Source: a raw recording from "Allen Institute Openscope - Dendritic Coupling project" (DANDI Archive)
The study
Predictive coding theories disagree on how apical dendrites, which tend to receive top-down input, couple to their cell bodies when visual input matches or violates predictions. Mice were habituated to Gabor-patch sequences and natural movies, whose patterns were violated in later sessions, while two depths of visual cortex were imaged together.

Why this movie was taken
It is one of many recordings, an excerpt not chosen for its content, with movies in their habitual forward direction. Awake head-fixed male mouse 644972 (Rbp4-Cre;Camk2a-tTA;Ai93, 156 days old), lateromedial visual area; GCaMP6f in layer 5 pyramidal neurons, brighter when calcium rises. Left: nominal depth 29 µm, aimed at apical dendrites. Right: 318 µm, aimed at cell bodies. Contrast is fixed but set separately per panel; a bright cell can ghost at the same spot in the other panel (crosstalk). Two-photon, 9.5 Hz, denoised and motion-corrected by the authors, 3 raw frames averaged per frame (about 0.3 s); 160 frames, 0 to 50.12 s. Scale not recorded. Movies: 'worms' 0.7-9.7 s, 'Touch of Evil' 10.7-19.7 s, 'worms' 20.7-29.7 s and 30.7-39.7 s, 'flower' 40.7-49.7 s, with 1 s blanks between. Recorded running speed is 0 throughout.

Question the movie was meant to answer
Which structures in each plane change brightness, when relative to the movies and blanks, and do changes in the two planes coincide?

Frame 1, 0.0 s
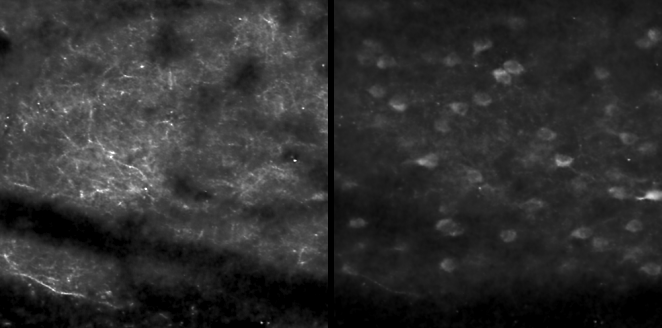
Layer 5 pyramidal neurons link two levels of this cortex: their cell bodies sit deep and fire the output spikes, while each sends an apical dendrite up to branch as a tuft in layer 1. In other work, basal and perisomatic inputs carry much of the feedforward visual drive, whereas tufts receive a large share of feedback from higher areas. Back-propagating spikes and dendritic calcium spikes can couple the compartments; inhibition or weak tuft drive can leave them apart. GCaMP6f reports the calcium from either, outlasting the spikes by a few hundred milliseconds. The movies will test whether tufts and somata rise together.

Now, before the first movie, the stationary mouse's network can show only its starting state. The superficial plane holds a dense mesh of fine tuft branches, interrupted by a broad dark band, probably a surface vessel that also shades the deep plane's lower margin. Below, most somata are dim rings, because the indicator is largely excluded from their nuclei. A few are brighter, notably one cut by the edge of the field, but one frame cannot separate ongoing firing from strong expression. The thin process near the deep plane's lower margin matches a bright superficial dendrite, so it is probably crosstalk.

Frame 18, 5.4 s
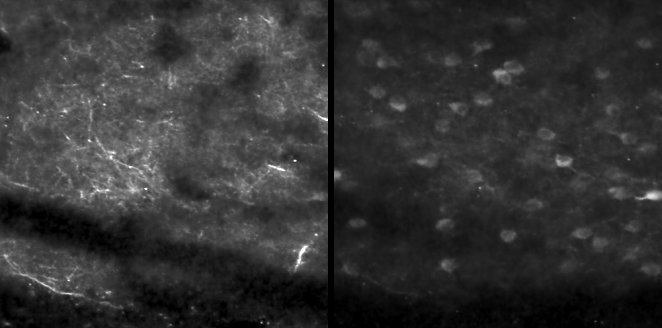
The layer 5 neurons respond to 'worms' sparsely and in turn, as if each fires when a different part of the movie suits its input. One soma builds from 1.6 s to a peak at 2.5 s, and a second, nearer the vessel's shadow, brightens by 2.5 s; both have mostly faded by 3.5 s. A third then lights up at 3.5 s and has mostly faded by 4.4 s. Such transients probably reflect short spike bursts, with GCaMP6f decay shaping their fall. Two somata bright at the start have dimmed, suggesting calcium left from earlier firing.

The first two transients bring no comparable tuft flare, but the third does: short branches beyond the vessel brighten strongly in the same frame as that soma and fade by 4.1 s. No soma lies at their position, so this is probably genuine dendritic calcium, perhaps in that neuron's own tuft, though one coincidence cannot show it. At 5.4 s, three separate dendritic segments near one edge brighten together, perhaps branches of one neuron's tuft in a widespread calcium event. A soma at the opposite edge of the deep plane rises in the same frame, but nothing links them; the parent soma may lie out of view. The persistently bright edge soma favours strong expression or sustained firing.

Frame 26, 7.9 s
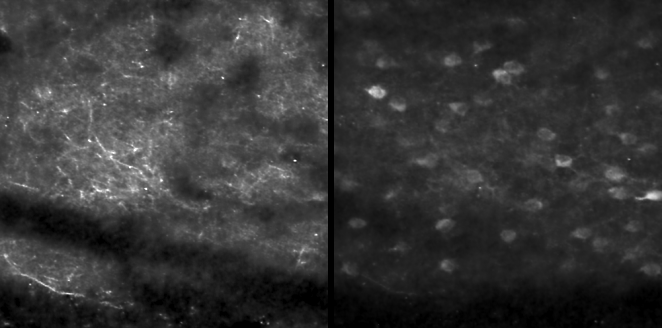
The three tuft segments end their calcium event together: still bright at 5.7 s, they have almost returned to baseline by 6.3 s. That shared fall strengthens the case for one neuron's tuft, with calcium clearance and GCaMP6f unbinding setting the decay. The soma at the opposite edge fades over the same interval, but one coincidence across the whole field does not make it the parent; common input could time both.

After a quiet second, another soma starts to brighten faintly near 6.9 s, is strong by 7.6 s and stays so at 7.9 s, probably through a spike burst. A few others then rise more weakly, keeping the 'worms' response sparse and staggered. The superficial glow that accompanies the strongest soma, and a patch matching another newly raised soma, lie at those cells' own positions, so crosstalk is likelier than tuft coupling. A short tuft segment elsewhere brightens at 7.9 s without a soma at its spot, so it is probably genuine dendritic calcium.

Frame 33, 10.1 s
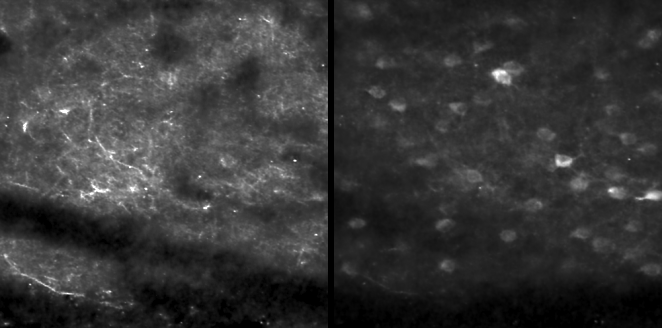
The layer 5 network changes from staggered firing to a wider synchronous event just after 'worms' ends. During the movie's last seconds, somata still take turns: the strong one fades from 8.2 s to near baseline by 9.5 s, one near the edge soma peaks at 8.2 s, and another appears at 9.1 s, peaks at 9.5 s and is declining at 9.8 s. The tuft segment that began brightening at 7.9 s peaks at 8.2 s and is mostly gone by 8.8 s. As the last soma rises, the end of a long tuft branch and a short segment near it flare together at 9.1 s and fade by 9.8 s. Neither has a soma at its position, so both are probably genuine dendritic calcium.

At 10.1 s, in the blank, three separated somata brighten within one frame, and several scattered tuft branches flare, including short segments toward one edge and a branched piece beside the vessel. Those branches have no somata at matching positions, so they are probably genuine dendritic calcium; the patch matching the central soma is probably crosstalk. This event recruits more structures in both planes than the earlier coincidences did. The first faint rises come at 9.8 s, just after the movie stops, so offset may have driven it; spontaneous activity is also possible, and shared timing does not prove that these tufts belong to these somata.

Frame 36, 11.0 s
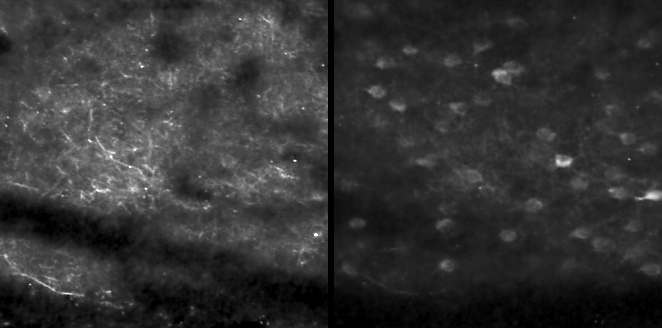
The joint event in the blank splits into components with different time courses, so it was not one uniform burst. The central soma climbs to its peak at 10.4 s and is still above its neighbours at 11.0 s, while the upper soma already falls from 10.1 s and the one near the edge soma has faded by 10.7 s. The tufts divide too: the short segments toward one edge largely collapse by 10.4 s, but the branched piece beside the vessel and a separate short segment are brightest then, and mostly fade by 10.7 s. At least two dendritic sources probably contributed. The superficial patch at the central soma's position rises and falls with it, strengthening the crosstalk reading.

As 'Touch of Evil' begins, one previously inconspicuous soma reaches its peak at 10.7 s and another starts to brighten modestly; both persist at 11.0 s. The first was already rising at 10.4 s, in the blank, so movie onset did not start it; onset drive remains plausible for the second. In the superficial plane a small spot and a short branch near one edge brighten at 11.0 s, too briefly followed to interpret.

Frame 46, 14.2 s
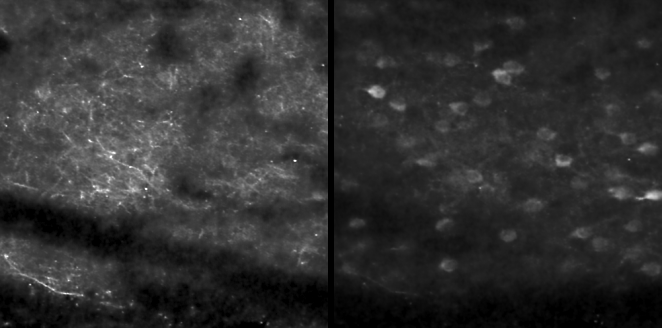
The layer 5 network returns to staggered firing during 'Touch of Evil', but one neuron now responds for much longer. Its soma, modest at 11.0 s, is strong by 11.7 s, peaks at 12.0 s, stays high through 13.6 s and is clearly falling by 14.2 s. A plateau near 2 s outlasts the decay expected from one short burst, so it probably fired repeatedly while the scene suited its input. A soma near the opposite edge climbs later, to a maximum at 12.9-13.2 s, and a dim, diffuse one joins at 13.2-13.6 s, perhaps slightly out of focus. A thin deep process flares at 12.0-12.6 s and fades by 13.2 s.

The tufts show no comparable sustained rise. The superficial patch at the strong soma's own position is probably crosstalk, and the small spot and short edge branch raised at 11.0 s are down by 11.7 s. Prolonged somatic firing therefore need not visibly engage the sampled tufts, although this neuron's tuft may lie outside the imaged plane. In V1, around 40% of layer 5 somatic events weakened on the way to the tuft [PMC6974354], so somatic firing with little tuft calcium is not unusual.

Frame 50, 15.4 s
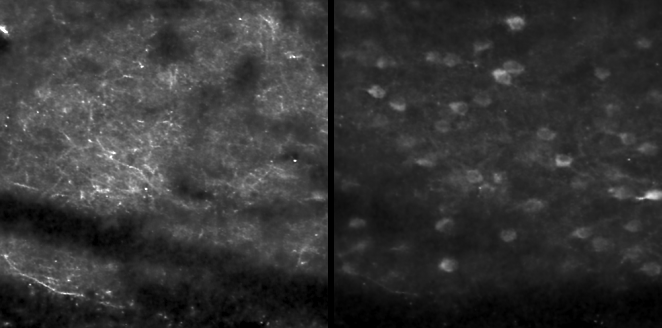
The layer 5 neurons keep handing activity from cell to cell during 'Touch of Evil', and a brief tuft event now joins while one soma is already active. The long-responding neuron and the one that peaked at 12.9-13.2 s keep clearing calcium, and both have lost most of their signal by 14.8 s. At 14.8 s a soma near the vessel's shadow peaks and then falls, as expected of a short burst. A small central cell also brightens and persists, while an upper soma begins a slower climb to its highest level at 15.4 s, probably through repeated spiking.

At 15.4 s two widely separated tuft segments, at opposite edges of the superficial plane, flare within one frame. Neither has a bright soma at its position, so genuine dendritic calcium is likelier than crosstalk. They overlap the upper soma's climb but follow its onset by about 0.6 s; that argues against simple invasion by its first spikes, though later spikes, a local dendritic event or other neurons could explain them.

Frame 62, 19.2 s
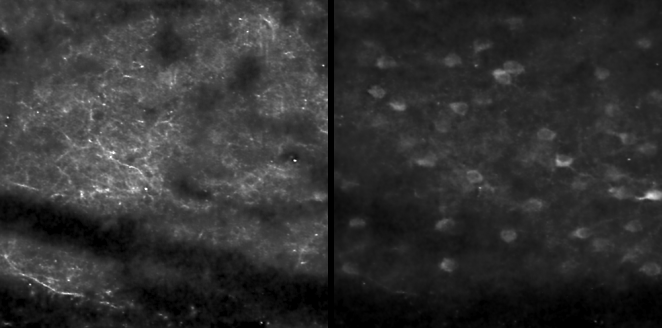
The layer 5 network goes quiet and then produces another joint event, this time well inside 'Touch of Evil', so movie offset is not required for both planes to rise together. The two tuft flares of 15.4 s are largely gone by 16.1 s, while the upper soma declines more slowly and nears baseline by 16.7 s.

Between 16.7 and 17.3 s, one soma brightens strongly, and a central soma, an upper one and one near the edge soma rise more modestly. A tuft segment at the superficial plane's edge and a short piece beside the vessel also flare without somata at their positions, so they are probably genuine dendritic calcium. The patch matching the strongest soma is probably crosstalk.

By 18.0 s the tufts and central soma have mostly fallen, but the strongest soma stays bright, fading through 18.6 s to a dim cell by 19.2 s, perhaps after a larger burst. Shared scene drive or a network-wide fluctuation could synchronise these cells; neither identifies whose tufts flared.

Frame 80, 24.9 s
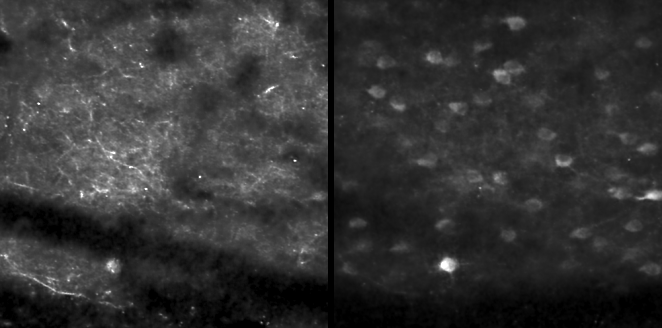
The layer 5 network stays quiet through the second movie offset, then resumes staggered firing as 'worms' repeats. At 20.2 s, about half a second into the blank, neither plane shows the joint rise seen at 10.1 s, which weakens offset drive as a reliable trigger.

Early in 'worms', one upper soma is bright at 21.1 s and down by 22.1 s, when its neighbour reaches a high level that lasts to about 23.0 s and then declines slowly, probably through repeated spiking. A soma above the persistently bright one follows at 24.0 s. Near the same time a row of small beads at one edge of the tuft mesh, and a pair of spots higher up, brighten together without somata at their positions, perhaps swellings on an axon or spines.

By 24.9 s a soma near the vessel's shadow flares strongly and several others rise modestly, while four separated tuft pieces brighten without somata at their positions: probably genuine dendritic calcium in another two-plane event. One of them also flared at 15.4 s. The superficial patch matching the strong soma is probably crosstalk. This comes 4.2 s into the movie, close to the first showing's tuft event at 4.7 s, but the segments active then stay dim now, so this is not the same tuft response repeating.

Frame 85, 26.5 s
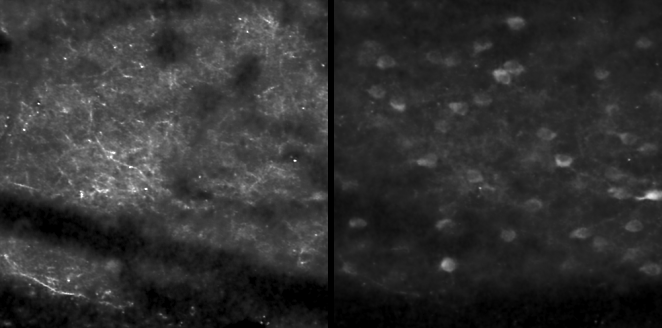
The layer 5 two-plane event ends in sequence: the tufts clear first and the strongest neuron keeps firing or holding calcium. Three tuft segments stay bright at 25.2 s and have largely collapsed by 25.5 s, while the branched piece near the upper margin has already faded at 25.2 s, so probably more than one dendritic source took part. The soma near the vessel's shadow is brightest around 25.2 s, with fine processes beside it, probably proximal dendrites. It remains very bright at 25.5 s, then falls steadily but is still raised at 26.5 s. Thin dendrites generally clear calcium faster than large somata, so this lag need not mean separate inputs.

An upper soma peaks later, at 25.5 s, as the tufts fall, probably in its own burst; the superficial patch at its position is probably crosstalk. The weaker somata from 24.9 s decline by about 25.8 s.

In movie time, these tufts are down by 4.8 s, whereas the first showing's segments, which were different ones, were still bright at 5.0 s. Both facts weaken a tightly scene-locked repeat.

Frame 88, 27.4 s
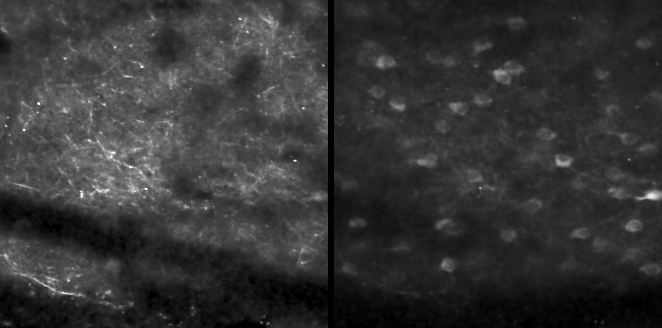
The layer 5 network returns to staggered somatic firing while most sampled tufts stay quiet. The soma near the vessel's shadow keeps clearing calcium, dropping to a modest level by 27.4 s, and the soma near the upper margin fades into a dim ring over the same interval. As they decline, two widely separated somata brighten by 27.1 s and rise slightly further by 27.4 s: an upper one, and one below the persistently bright edge soma. Their shared onset, within one 0.3-s frame, could reflect common drive, but two cells are too few to exclude chance. A short, thin deep process also appears faintly from 27.1 s, perhaps a dendrite or axon of a neuron outside the plane.

No tuft branch flares strongly with these rises, but the beads near one edge of the superficial mesh, active near 24.0 s, brighten again from 26.8 s and are still rising at 27.4 s. They start before either soma and lie away from both, so an axon's swellings or another cell's spines are likelier than either cell's tuft. The modest somatic signals may reflect only a few spikes, which probably raised tuft calcium little, or the cells' tufts may lie outside the imaged plane. The quiet branches therefore do not demonstrate uncoupling.

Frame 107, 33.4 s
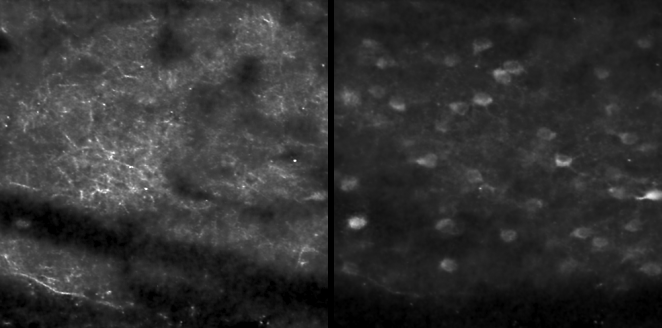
The layer 5 network quietens across the end of 'worms', then resumes staggered firing around the restart of the same movie. The two somata active at 27.4 s separate: the upper one has largely decayed by 28.4 s, while the one below the edge soma stays bright then and dims by 29.3 s. In the superficial plane the beads and spots peak at 28.1 s, together with an upper tuft segment that falls sooner, mostly by 28.7 s; none has a bright soma at its position.

In the blank, at 30.3 s, two somata start to rise, peaking at 30.6 and 30.9 s, but no tuft flare joins them, further weakening offset as a reliable trigger of two-plane events. Their rise also began before the movie restarted at 30.7 s.

A soma with a tapering proximal process is bright by 31.5 s, peaks at 31.8 s and fades by 33.4 s; an upper soma is high around 31.8-32.5 s. The persistently bright edge soma also brightens at 31.5 s, so its calcium varies on top of probably strong expression. At 33.4 s three somata near the opposite edge rise together, one strongly. That cell's superficial counterpart lies inside the vessel's shadow, making crosstalk much likelier than tuft calcium. No tuft branch clearly flares with these later somata.

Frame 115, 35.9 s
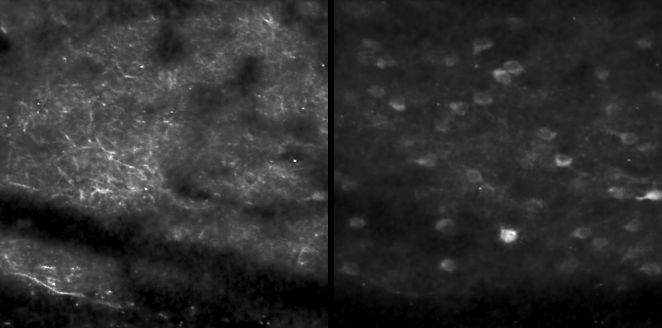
The layer 5 network hands activity from cell to cell again, then one neuron's burst returns together with a tuft cluster that has accompanied it before. The strong soma of 33.4 s and the weaker cells that rose with it decay through 34.4 s, as expected once spiking stops. A soma near the vessel's shadow peaks at 34.4-34.7 s and is falling by 35.0 s. Its neighbour, a dim ring until then, brightens by 35.6 s and is much brighter at 35.9 s, probably because it is still spiking.

Short tuft branches beyond the vessel flare from 35.6 s as well, in the same frame as that soma, with no bright soma at their position, so genuine dendritic calcium is likelier than crosstalk. The same branches flared with the same soma at 3.5 s. Two shared onsets, separated by half a minute, make this the best candidate so far for one neuron's soma and tuft rising together, although no path joins them and common input remains possible. The faint superficial patch at the soma's own position is probably crosstalk.

The pair fires 4.9-5.2 s into this 'worms' showing but 2.8 s into the first, which argues against tight locking to the scene.

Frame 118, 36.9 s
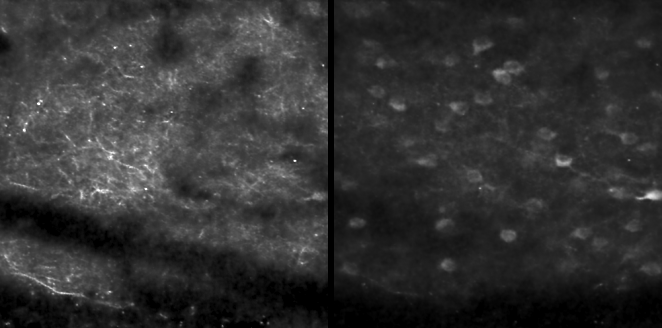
The layer 5 two-plane event ends as both compartments clear calcium, and a different set of superficial structures then becomes active without a new somatic burst. The bursting soma near the vessel's shadow drops sharply by 36.3 s and nears its dim state by 36.6-36.9 s, so its spiking probably stopped soon after 35.9 s. The branches beyond the vessel fade over the same steps, mostly by 36.3 s, as expected if they are its own tuft, though a shared fall is not proof.

From 36.3 s the beads near one edge of the tuft mesh brighten again, with the separate pair of spots higher up, and both are strong at 36.6-36.9 s. They have risen together before, near 24.0 and 28.1 s, so they probably belong to one neuron or share a strong input. No soma rises at their positions; their beaded arrangement suits swellings along an axon, but spines or dendrites crossing the plane remain possible.

In the deep plane, a long thin process emerges faintly beside a steadily moderate soma from 36.6 s. It could be that cell's dendrite or a passing neurite; the soma itself barely changes.

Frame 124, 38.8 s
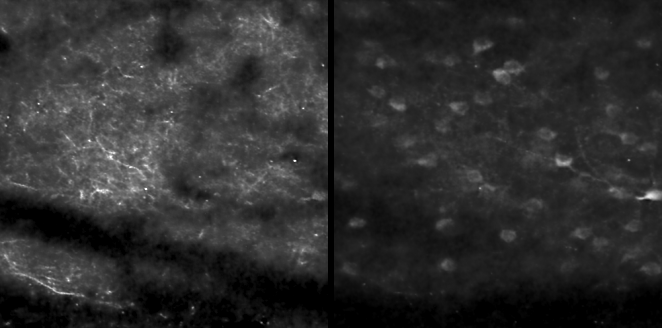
The layer 5 network passes from a brief somatic burst, joined by one tuft segment, to a separate dendritic event, so both coincident and staggered activity occur within a second. The beads and spots at the tuft mesh's edge decline unevenly and are mostly clear by 38.5 s. The soma near the deep plane's upper margin brightens from 37.2 s, peaks at 37.8 s and is nearly back to baseline by 38.5 s, probably after a short spike burst. A short segment near the vessel brightens and peaks with it at 37.8 s and falls by 38.1 s. It has no bright soma at its position, so it is probably genuine dendritic calcium, parentage unknown.

At 38.1 s, as that soma falls, two upper tuft segments flare, with a third nearby rising weakly; all are fading by 38.8 s. The same segments flared together at 24.9 s, so they probably share one neuron's tuft. Their lateness argues against invasion by this soma's first spikes; local synaptic drive or a neuron outside the deep plane could explain them.

The long process beside the steady moderate soma persists, while a beaded neurite gradually emerges nearby. It could be an axon or thin dendrite gaining calcium, but a slight focal shift could also reveal it.

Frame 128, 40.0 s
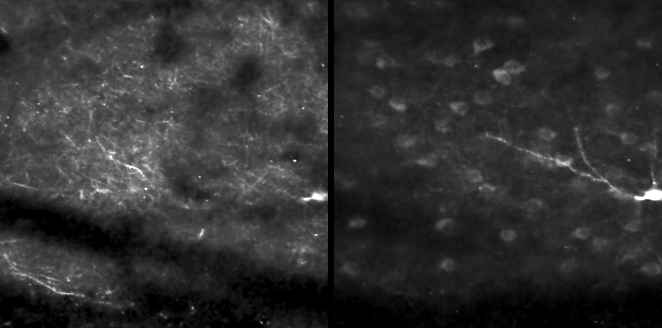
The neuron with the persistently bright edge soma now fires strongly enough to load its dendritic tree with calcium. From a first rise near 39.4 s, its soma and two long branches brighten sharply by 39.7 s and further by 40.0 s, together with a third process rising from the soma. Back-propagating spikes from a burst probably invade these dendrites; they would travel far faster than 0.3-s frames can resolve. The long process and the beaded neurite now join one stem leading to the edge soma, so both are probably its dendrites, and the moderate soma merely lies along the path.

The superficial patch at the edge soma's position is probably crosstalk. The short segment near the vessel, active at 37.8 s, brightens again from about 39.4 s, and part of a long tuft branch farther away flares from 39.7 s to a peak at 40.0 s. Neither has a matching bright soma, so both are probably genuine dendritic calcium. Rising with this burst, they could be the edge neuron's own tuft, although the short segment also flared earlier with a different soma. The burst spans movie offset, but its early rise argues against offset as the sole trigger.

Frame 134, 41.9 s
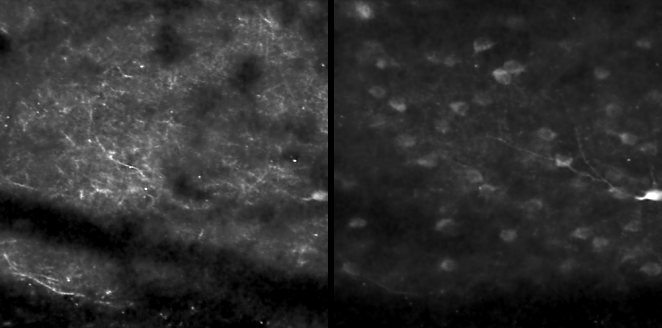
The edge neuron's burst ends, and its dendrites clear calcium well before its soma. Its branches dim at 40.3 s and are faint by 41.0 s, probably because thin processes have more membrane per volume to pump calcium out. The soma's core stays saturated, but the bright area shrinks only after 41.3 s, and its probable crosstalk patch falls slowly over the same time, so somatic calcium lasts longer. The long tuft branch active at 40.0 s has mostly faded by 40.7 s; the short segment near the vessel declines more slowly and is back near baseline by 41.9 s.

As 'flower' begins, a new two-plane event appears. Two widely separated somata brighten at 40.7 s, peak at 41.0 s and are near baseline by 41.6 s. Beyond the vessel, two compact spots and a short branch at the field's edge rise and peak with them, though the brightest spot keeps a longer tail. No somata match them, so they are probably genuine dendritic calcium; the spots may be dendrites crossing the plane. Onset drive is plausible, but earlier onsets gave no consistent joint rise. By 41.9 s another soma, far from the edge neuron, fires alone.

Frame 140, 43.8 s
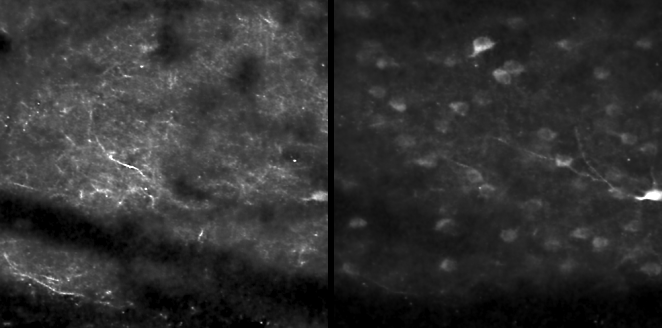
The layer 5 network goes quiet, then produces another abrupt two-plane event within 'flower', about 3.1 s after its start. The soma that was firing alone at 41.9 s fades through 42.6 s and is dim by 43.2 s, as expected once its spiking stops. For the next few frames neither plane shows a clear new transient, and the edge soma's calcium drains until its superficial patch is nearly back to its earlier level.

At 43.8 s an upper soma and its tapering proximal process brighten within one frame, probably through a spike burst, and a nearby soma rises weakly. The edge neuron fires again in the same frame: its soma brightens and its probable crosstalk patch jumps. A long tuft branch above the vessel and the short piece beside it also brighten together. Neither has a bright soma at its position, so genuine dendritic calcium is likelier than crosstalk. Both tuft pieces also rose with the edge neuron's burst at 39.7-40.0 s, which makes that neuron a candidate parent, but the upper soma's simultaneous burst leaves common drive possible.

The edge neuron's deep branches remain only faintly visible up to this frame, so its new burst has barely reached them yet.

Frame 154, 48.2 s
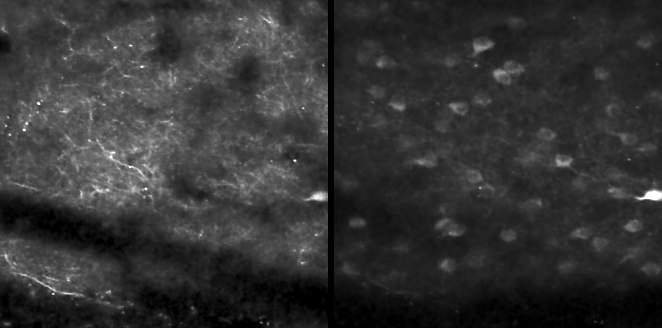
The 43.8 s event in the layer 5 network grows into its strongest coincidence during 'flower'. The upper soma peaks at 44.1 s and then declines steadily. The edge neuron's two long branches brighten along their length by 44.1-44.4 s, and the long tuft branch and the short piece beside the vessel reach their highest level at 44.4 s. The two tuft pieces then part: the short piece falls early, while the long branch stays high and brightens slightly again at 45.4 s, when the edge neuron's patch and proximal process are also at their brightest and the upper soma is still falling. That favours the edge neuron as the long branch's parent. In a recording of this mouse six days later, what appears to be the same branch flared with two of this neuron's bursts and not with the upper soma's. No path joins them here, so common drive remains possible.

The edge neuron's branches are faint by 46.0 s and almost invisible by 48.2 s, but its soma and patch stay well raised, so it probably keeps spiking at a lower rate.

A lower soma, still bright at 45.4 s, is dim by 46.0 s. By 47.6 s one soma below the edge cell brightens, without a clear tuft flare. The beads and spots near the opposite edge stay raised from about 45.1 s.

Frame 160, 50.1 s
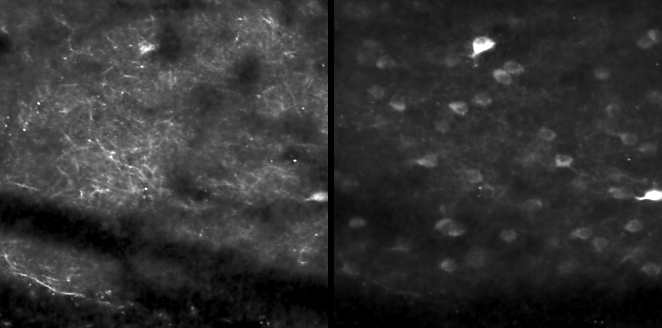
The layer 5 neurons finish 'flower' with activity in both planes, then one fires strongly as the blank begins. The upper soma active at 44.1 s rises only modestly at 48.2-48.5 s, and the long tuft branch above the vessel barely changes.

A branched tuft piece near the upper margin, faintly raised at 48.5 s, flares at 48.9 s, has fallen by about half at 49.2 s and is near baseline by 49.5 s. It has no bright soma at its position, so this is probably genuine dendritic calcium. A central soma rises with that flare but peaks later, at 49.2 s, and another upper one peaks at 49.2-49.5 s. The same tuft piece flared at 24.9 s without either of them, which argues against both as its parent.

By 49.8 s the upper soma that burst at 43.8-44.1 s and its proximal process brighten within one frame, and they stay bright at 50.1 s, probably through a new burst. The matching superficial patch is probably crosstalk. Neither the long tuft branch nor the piece near the vessel follows this strong burst, so they are less likely to be its tuft. The edge soma and its patch are still bright but slowly falling, with no new transient. Offset drive is possible, but earlier offsets gave inconsistent responses.

